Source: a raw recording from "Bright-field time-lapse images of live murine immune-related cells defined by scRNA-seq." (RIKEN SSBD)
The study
The depositors filmed single live mouse cells, then isolated each with an automated cell picker and profiled it by single-cell RNA sequencing, which gave its type. One set covers three cell lines (T cell, leukemia, hematopoietic progenitor); the other covers primary blood CD4+ T, CD8+ T and B cells.

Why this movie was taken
It is one of many recordings pairing a cell's label-free images with its sequencing-defined type, and was not chosen for any event. It shows one cell assigned to the leukemia line; the three lines appear to have been imaged as a mixture (inferred from the file name). Greyscale bright field, one focal plane, 20x objective; brightness is optical contrast and depends on focus, not a reporter. 30 frames, 1 min apart, 0 to 29 min. The field is 32 x 32 µm, enlarged 4x to 0.08 µm per pixel, with fixed contrast and no frames averaged or dropped. The crop appears re-centred on the cell, so travel cannot be measured and background objects may shift. No treatment or control is recorded; medium, temperature and substrate are unknown.

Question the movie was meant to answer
What do the outline, size and internal texture of this cell look like over 29 min, and do they change?

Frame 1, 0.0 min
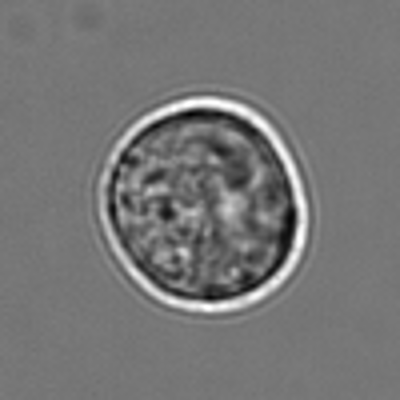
A single mouse leukemia cell sits alone, rounded and intact, with no neighbour in view to touch or signal to it by contact. In such blood-derived cells generally, a contractile actomyosin cortex under the plasma membrane pulls the cell toward a sphere, while membrane-cortex attachment and osmotic balance hold its volume. Proliferating leukemia lines usually carry a large nucleus with prominent nucleoli, surrounded by cytoplasm packed with mitochondria, vesicles and lipid droplets that motors and diffusion keep moving.

This cell is about 15 to 17 µm across, large beside a resting lymphocyte and in keeping with a growing, cycling cell, though its cycle stage cannot be read. Its smooth, continuous outline, with one slightly flattened flank and no blebs, protrusions or furrow, suggests a cortex under fairly even tension and a membrane that is holding. The interior is uneven: fine granules crowd one side, probably organelle-rich cytoplasm, while the other has broader, softer patches that may be nucleus with nucleoli or chromatin. Refractive index and focus make this contrast, so neither identity is certain.

With no stimulus recorded, the movie asks whether shape, volume and organelle arrangement hold steady over half an hour. One frame cannot show motion or prove viability.

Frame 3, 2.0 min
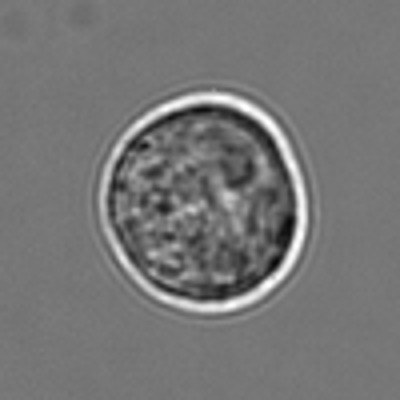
The cell keeps its form while its contents stir. Over two minutes the fine granules on the crowded side change pattern from one minute to the next, yet one compact dark body among them stays close to where it was. That combination fits small organelles jostling through a crowded cytoplasm that holds larger bodies in place. In other mammalian cells, both thermal motion and ATP-driven forces from motors and actomyosin can move small organelles by about a micron in a minute, so this stirring alone does not prove active metabolism.

On the opposite side, the broad soft patch and its brighter neighbour persist, although the patch now looks more like a curved rim around a paler centre. Its persistence is compatible with nuclear structure, but a slight focus shift or tilt could change its look. The flattened flank also remains, and the outline changes too little to show swelling or contraction, so cortex and volume appear steady.

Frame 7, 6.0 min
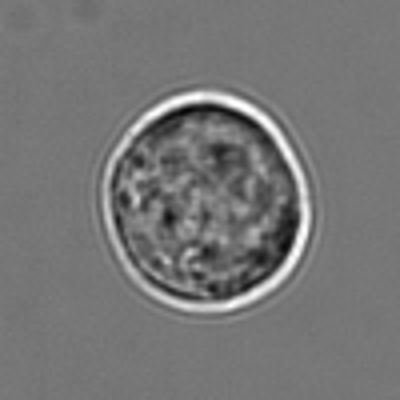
The cell's interior changes view while its cortex holds. The curved rim in the smoother half, a candidate nucleolus or clump of chromatin, stays recognisable through 5 min, though its shape varies. At 3 min a second, softer round patch nearly 3 µm across lies beyond the pale wedge, which would suit a nucleus with more than one nucleolus, but it is lost by 4 min. By 6 min the rim has given way to a diffuse dark patch nearly 2 µm further round the smoother half, and the pale band beside it has broken up. This is the sharpest internal change so far.

The likeliest explanation is that the whole cell shifted in angle and depth, bringing a different slice into focus. Between 4 and 6 min the texture of both halves turns together by roughly 10 degrees, anticlockwise as imaged, and what does not match after that turn must reflect depth, tilt or real movement. Chromatin or nuclear envelope remodelling is possible, but one frame cannot show it, and no condensed chromosomes are recognisable.

Granules keep rearranging. A dark body recurs near its earlier place after blurring at 3 and 4 min, so one held body passing in and out of focus is plausible but not secure. The outline flexes slightly without blebs or clear size change, so volume control appears intact.

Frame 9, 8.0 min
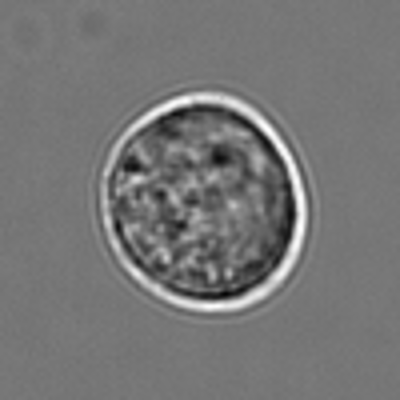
The cell settles into its new internal arrangement instead of returning to the old one. The diffuse dark patch that replaced the curved rim stays in place through 7 min and is compact and darker by 8 min. Its persistence argues against a one-frame flicker and suits a discrete dense body, perhaps a nucleolus or chromatin clump, coming into focus after the nucleus or cell shifted. Real condensation would also darken it, but a focus change is simpler and no chromosomes are resolved.

Across the cell, a dark body stands out beneath the flattened flank from 7 min, while the dark cytoplasmic crescent on the opposite margin thins and the region inside it becomes smoother. Such changes on both sides favour a slight turn or depth shift, with organelles also moving through the cytoplasm. The central granule cluster is still reshuffling.

The cortex flexes gently: the flank is most angular at 7 min and rounder by 8 min, with no blebs or clear size change, so the cell still holds its volume.

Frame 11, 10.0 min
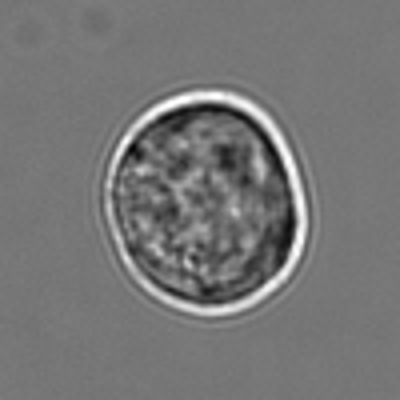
The cell lengthens slightly and begins to turn. From 8 to 10 min the texture of both halves shifts together by about 8 degrees, clockwise as imaged. Over the same two minutes the margin beside the presumed nucleus, the flattest part of the cell since the start, straightens further and ends in a blunt shoulder, while the flank on the granular side that was angular at 7 min is rounder. The long axis reaches about 1.15 times the short one, from about 1.1 at 8 min. Uneven actomyosin tension could reshape the cortex this way, but so could slow rolling of a slightly non-spherical cell. The cell has no bleb, furrow or clear size change, so its membrane and volume control appear intact.

Inside, the compact dark body in the smoother half broadens by 9 min and becomes a longer, patchy group by 10 min, with a pale band along its outer side. This weakens the idea that its darkening at 8 min began progressive chromatin condensation. A nucleolus or chromatin clump carried by a turning cell through the focal plane fits better, though its identity remains unproven. Dark material also thickens inside the shoulder, perhaps displaced cytoplasm or a new optical slice.

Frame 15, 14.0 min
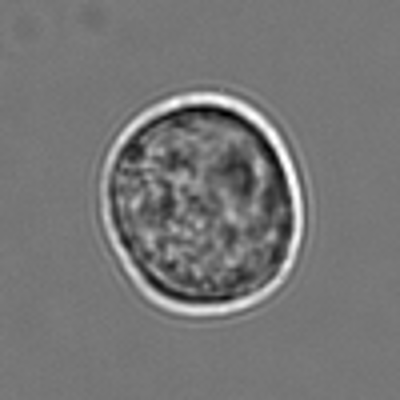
The cell keeps the same internal body while it turns, which favours changing angle and depth over progressive nuclear remodelling. The compact dark body in the smoother half, clear at 11 min, fades into faint streaks at 12 min, returns as a patchy pair at 13 min and is hook-shaped by 14 min, with the pale band still along its outer side. A nucleolus or chromatin clump leaving and re-entering the focal plane would behave this way. Dissolving and rebuilding in two minutes is much less likely, though one plane cannot exclude real shape change.

The granular half and the smoother half turn as one, clockwise by about 10 degrees overall and mostly between 13 and 14 min, so part of the granules' motion is shared and not random. Their fine pattern also loses detail from minute to minute, from depth change and from their own movement.

The cortex still deforms locally: the straight margin's shoulder softens by 14 min, while a margin on the granular side is flat from 12 to 14 min, with a slight kink at 12. Shifting actomyosin tension or rolling could do this. Overall size barely changes, so the cell shows no sign of net swelling or shrinkage.

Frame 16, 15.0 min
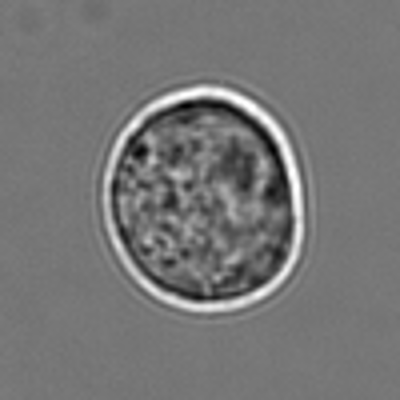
The cell's cortex relaxes in one place as it straightens in another, so its flattening is temporary and not a fixed feature. The margin on the granular side, flat since 12 min, has rounded out by 15 min and the dark band inside it has thinned. The margin beside the presumed nucleus is straighter again, with a slight kink. Overall size is unchanged, which fits shape change at near-constant volume, through either local shifts in actomyosin tension or slow rolling.

Inside, the hook-shaped body opens into a patchy pair of streaks at about the same site, much like its form at 13 min. This again favours one persistent body, perhaps a nucleolus or chromatin clump, seen at varying depth or angle. Dark bodies near the margin sharpen on both sides of the cell, and the granules look more separate. A small depth change would explain all of this together, so it need not mean that organelles condensed or newly formed.

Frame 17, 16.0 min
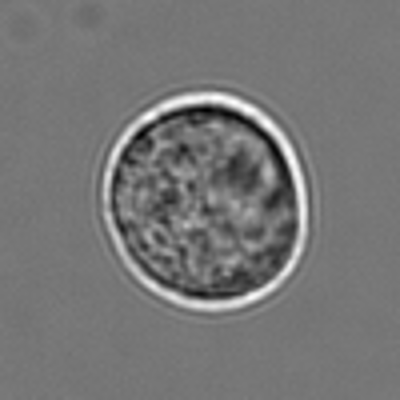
The cell rounds slightly as its outline evens out: the kink beside the presumed nucleus smooths into a continuous curve, and the cell becomes a little shorter and broader, with little change in projected area. Actomyosin tension evening out around the cortex would do this at near-constant volume, and so would a slight roll. The kink lasted only about a minute, so it was not an early furrow.

Inside, the patchy pair of streaks draws into a more compact but still two-part body in the same part of the cell, with its pale neighbour and the dark body near the adjacent margin both still present. On the granular side, the dark body that sharpened at 15 min fades to a diffuse patch. Because the two sides do not change alike, a uniform focus shift is not enough; tilt or organelles moving out of the plane probably contributes. The whole interior also turns clockwise by about 5 degrees, and once that is allowed for much of the granule pattern carries over. The granules are thus partly carried with the cell, and the short streaks some of them form do not establish directed transport.

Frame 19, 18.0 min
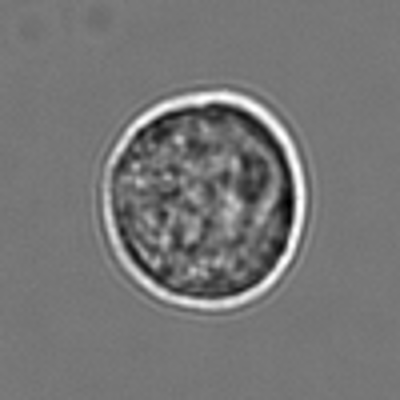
The whole cell is turning, and its presumed nucleus turns with it. From 16 to 18 min the granular and smoother halves rotate together by about 12 degrees, clockwise as imaged. The dense two-part body stretches along the near margin at 17 min, then gathers into an oval by 18 min. It has moved about 1.5 µm round the cell and lies somewhat closer to the edge, rather more than the shared turn alone would carry it, so tilt or a change in its visible outline probably adds to this. The pale band on its outer side lengthens into a smooth arc that now wraps it. The arc could be the nuclear boundary, or an optical fringe around a dense body. The body's continued survival again favours a nucleolus or chromatin clump seen from a new angle over disassembly.

Bright points appear on the granular side at 17 min and some remain at 18 min. Lipid droplets or vesicles entering a suitable focal depth could produce them, so they need not be newly made.

The outline also changes: the cell lengthens slightly at 17 min and shortens again by 18 min, when the granular-side margin straightens and a tiny notch marks the rim nearby. Size is steady and no bleb or furrow forms.

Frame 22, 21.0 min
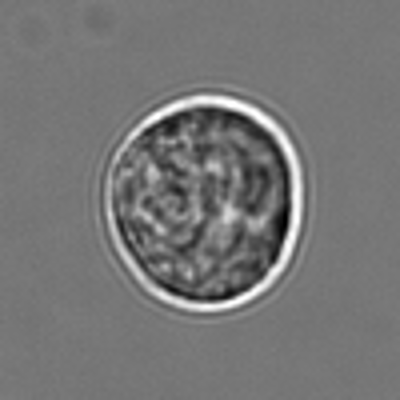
The cell pauses and then turns again. Between 18 and 20 min it holds its orientation, and between 20 and 21 min both halves rotate together by about 9 degrees, in the same clockwise sense as before. Size stays within a few percent.

The sharpest change in texture comes with that turn, so depth or tilt probably changed too. On the granular side, bright points still dominate at 19 min, dark spots stand out at 20 min, and curved, partly nested lines replace much of the grain by 21 min. Vesicles or droplets can switch from bright to dark as they cross focus, so this need not mean a change in composition. The curved lines could be membranes or overlapping out-of-focus fringes.

The dense body persists near its margin, opening into streaks at 19 min, blurring at 20 min and showing streaks again at 21 min. Its pale outer arc lasts through 20 min, then breaks up, so reading that arc as nuclear boundary is now less secure. Nuclear envelope breakdown is possible but unsupported, as no chromosomes are recognisable.

A round dark body near the granular-side margin is most distinct at 19 min. It lies where the body that sharpened there at 15 min would have been carried by the turning, so it is probably the same one back in focus. The small rim notch is gone by 19 min, so it was not an early furrow.

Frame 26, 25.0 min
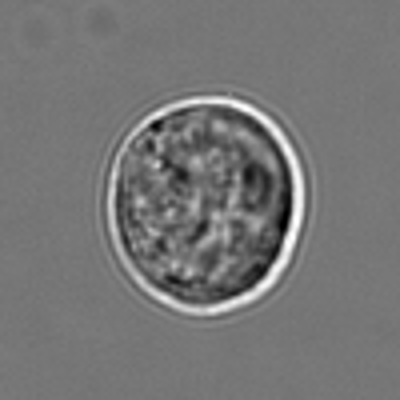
The cell's clockwise turning comes to a stop. It turns about 5 degrees more by 22 min, then swings back and forth by less than 10 degrees, so the larger internal bodies stay roughly in place while smaller organelles change around them. The dense body near the margin shows a dark rim with a paler centre at 22 min, parallel streaks at 23 and 24 min, and a dark C-shape by 25 min. Repeated changes of form in one place still fit a nucleolus or chromatin clump seen at varying depth or angle. A pale arc beside it is clearer again by 24 min, making nuclear envelope breakdown at 21 min still less likely.

On the granular side, the nested lines largely break up by 22 min and only partly recur, so overlapping optical fringes now seem likelier than stable membranes. Nearby, a small dark body holds its site through 24 min, and another persists from 23 to 25 min, suggesting that crowding or cytoskeletal attachment restrains them.

The outline is most angular at 22 min and rounds by 23 min, then flattens slightly on another margin by 25 min. The projected area dips about 5 percent at 23 and 24 min and has partly recovered by 25. The granular-side rim is also thin and faint then, so tilt or focus explains the dip at least as well as water loss. No bleb or furrow forms.

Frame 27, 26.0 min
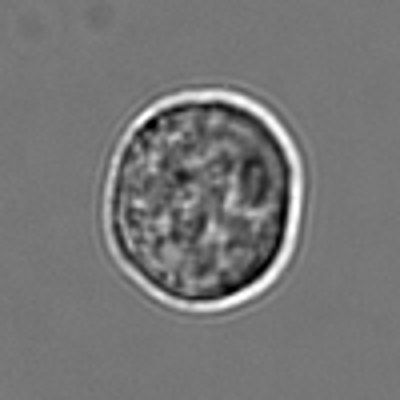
The cell's cortex becomes more angular at almost unchanged size: a very shallow dip appears at one pole, a slight corner marks the margin beside the presumed nucleus, and the lower granular-side margin straightens. Local differences in actomyosin tension could do this at constant volume, as could a slight roll. The dip is shallow and has no matching indentation opposite, so it is not evidence of a furrow.

The dense body stays at its site and changes from a C-shape to an upright arch, two dark limbs joined at one end around a paler centre. This supports one persistent body, though a solid nucleolus and a folded or hollow structure could both look this way. The dark band inside the rim is more even around the cell, so a small depth change probably contributes.

Among the granules, one of two neighbouring dark bodies remains while its partner fades, and the body at the nearby margin persists. Organelles therefore differ in how long they stay in the focal plane.

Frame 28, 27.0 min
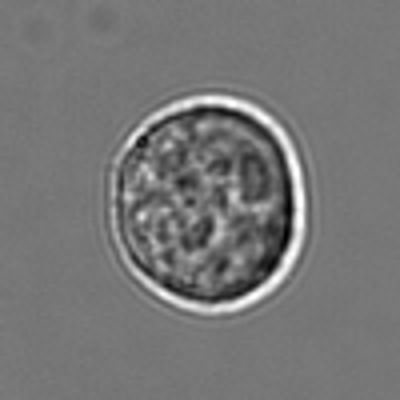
The cell turns back, by about 9 degrees anticlockwise as imaged, as its outline rounds. The dark body at the granular-side margin sits about 1.5 µm farther from the pole that had the dip, while the dense body on the other side moves toward that pole. The texture of both halves, and of the central as well as the outer cytoplasm, shifts by nearly the same angle. Such shared rotation points to the whole cell turning, more than to separate organelles drifting, and it reverses the clockwise turning seen up to 22 min. Central bodies hardly seem to follow because they lie near the axis, where the same angle covers little distance.

The dip and the corner beside the presumed nucleus are gone, and the lower granular-side margin is curved again. That flattening was therefore transient, and size is essentially unchanged.

The dense body's arch closes into an oval about 2 by 4 µm, with a dark rim and paler centre much as at 22 min. A large nucleolus slightly out of focus would fit, as would a hollow structure. The granular interior looks coarser, with a small dark spot beside the persistent central body, perhaps its faded partner returning to focus.

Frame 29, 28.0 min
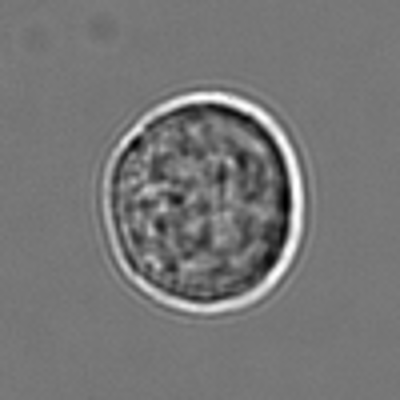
The cell's interior passes into a different optical slice while the structures near its edge stay put. The dense body's closed oval opens into streaks with a darker spot at one end, at the same site, much as it did at 23 and 24 min. Return to an earlier form again favours a nucleolus or chromatin clump at a new depth or angle over breakdown. The larger clump deeper in the cytoplasm fades, and the two central dark bodies give way to one about a micron away. That could be one of them displaced or another organelle entering focus, so its identity cannot be followed.

The dark body at the granular-side margin persists, drawn out along the rim with little movement relative to the cell edge. The turn suggested at 27 min therefore does not clearly continue. Beside it the cortex straightens, with a faint kink, as local tension or slight rolling would produce. The cell is perhaps slightly broader, within earlier fluctuation, with no bleb or furrow.

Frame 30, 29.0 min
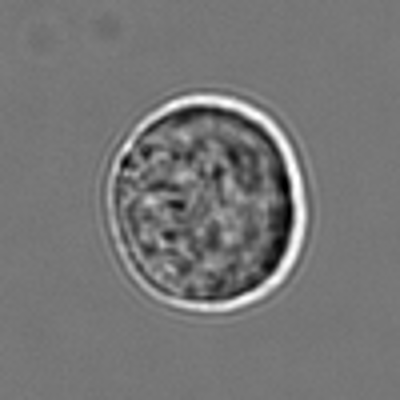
The cell turns again in the focal plane, by about 11 degrees anticlockwise, after almost pausing at 28 min. The body at the granular-side margin moves nearly 1.5 µm along the rim, away from the pole that earlier had the dip. The dense body on the opposite side moves about 1 µm toward that pole, its long axis tilts to match, and deeper granular bodies turn by the same angle over shorter distances. The faint rim kink travels with the marginal body, favouring rotation of the whole cell over stirring inside a fixed cortex.

This completes a slow rocking. The cell turned clockwise by about 50 degrees between 8 and 22 min and, mostly since 26 min, has come back by somewhat over half of that. Thermal rotation of a loosely held cell, fluid motion or active forces could each do this, and the movie does not separate them.

The dense body's streaks partly rejoin around a paler centre, while several dark bodies sharpen near the margin, so depth probably changes too. Over the 29 min, the cell mildly and reversibly changes outline without clear net size change, blebbing or division, consistent with an intact membrane and preserved volume control.

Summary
This leukemia cell behaves like a soft, rounded body that slowly rocks. Its cortex, probably under actomyosin tension, keeps it nearly round, while osmotic balance holds its volume. Only the shape, contents and turning are visible here; those mechanisms are known from other cells.

The cell starts rounded and intact, with a granular side and a smoother, presumably nuclear side. Its whole interior turns together, clockwise as imaged by about 50 degrees between 8 and 22 min, then back by somewhat over half of that by 29 min. Granules are carried with this turn and also change among themselves. A dense body in the smoother half, perhaps a nucleolus or chromatin clump, travels with it, appearing compact at 8, hooked at 14, arched at 26 and oval at 27 min. Turning plus changing depth explains this more simply than repeated disassembly.

The flattest margin, beside the dense body, is present from the start and tends to turn with the cell. Smaller changes come and go on top: a kink at 15 min, a shallow dip at 26 that is gone by 27.

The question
The movie answers this partly. Outline and size are clear: the cell is a smooth, slightly irregular round, about 15 to 18 µm across, with no clear net size change between 0 and 29 min. Projected area dips about 5 percent at 23 and 24 min while part of the rim is faint, which may be optical. No blebs, sustained protrusions or furrow form.

Texture is also clear as a pattern: granules on one side, broader patches on the other, with details changing each minute. Much of the change in position is shared turning. The rest is not resolved: one focal plane cannot separate organelle movement from tilt or focus shifts, nor identify the nucleus. One cell cannot show what distinguishes leukemia cells from the other lines. Three other recordings of this line show cells that extend protrusions and change shape strongly, so this quiet, round state is not typical of all of them.

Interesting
1. The cell rocks as one body. The two halves and the inner and outer cytoplasm turn by nearly the same angle, about 5 degrees in a typical minute, and the outline tends to follow by a smaller angle. Confidence in the turning is high, in its cause low. A free sphere of this size in a watery medium should turn thermally by roughly 11 to 13 degrees a minute, so no motor is needed; loose attachment could slow it, and the same motion out of plane would produce the depth changes. Faster z-stacks with surface beads and a nuclear dye, with and without myosin inhibition, compared with fixed cells, would test it.

2. The dense body sometimes shows a dark rim and paler centre (22, 26 and 27 min). It could be a large nucleolus, a nuclear fold or a defocus effect. Its persistence is fairly secure, its identity is not. DNA and fibrillarin labelling with confocal stacks would tell.

3. The cell stays round and without protrusions for 29 min, unlike the three other recordings. It may be poorly attached, resting, or rounding up before division, as animal cells do on entering mitosis (PMC7423972), though no chromosomes are recognisable. Confidence in the contrast is high, in any reason low. Longer filming with a DNA dye and an adhesion marker would decide.

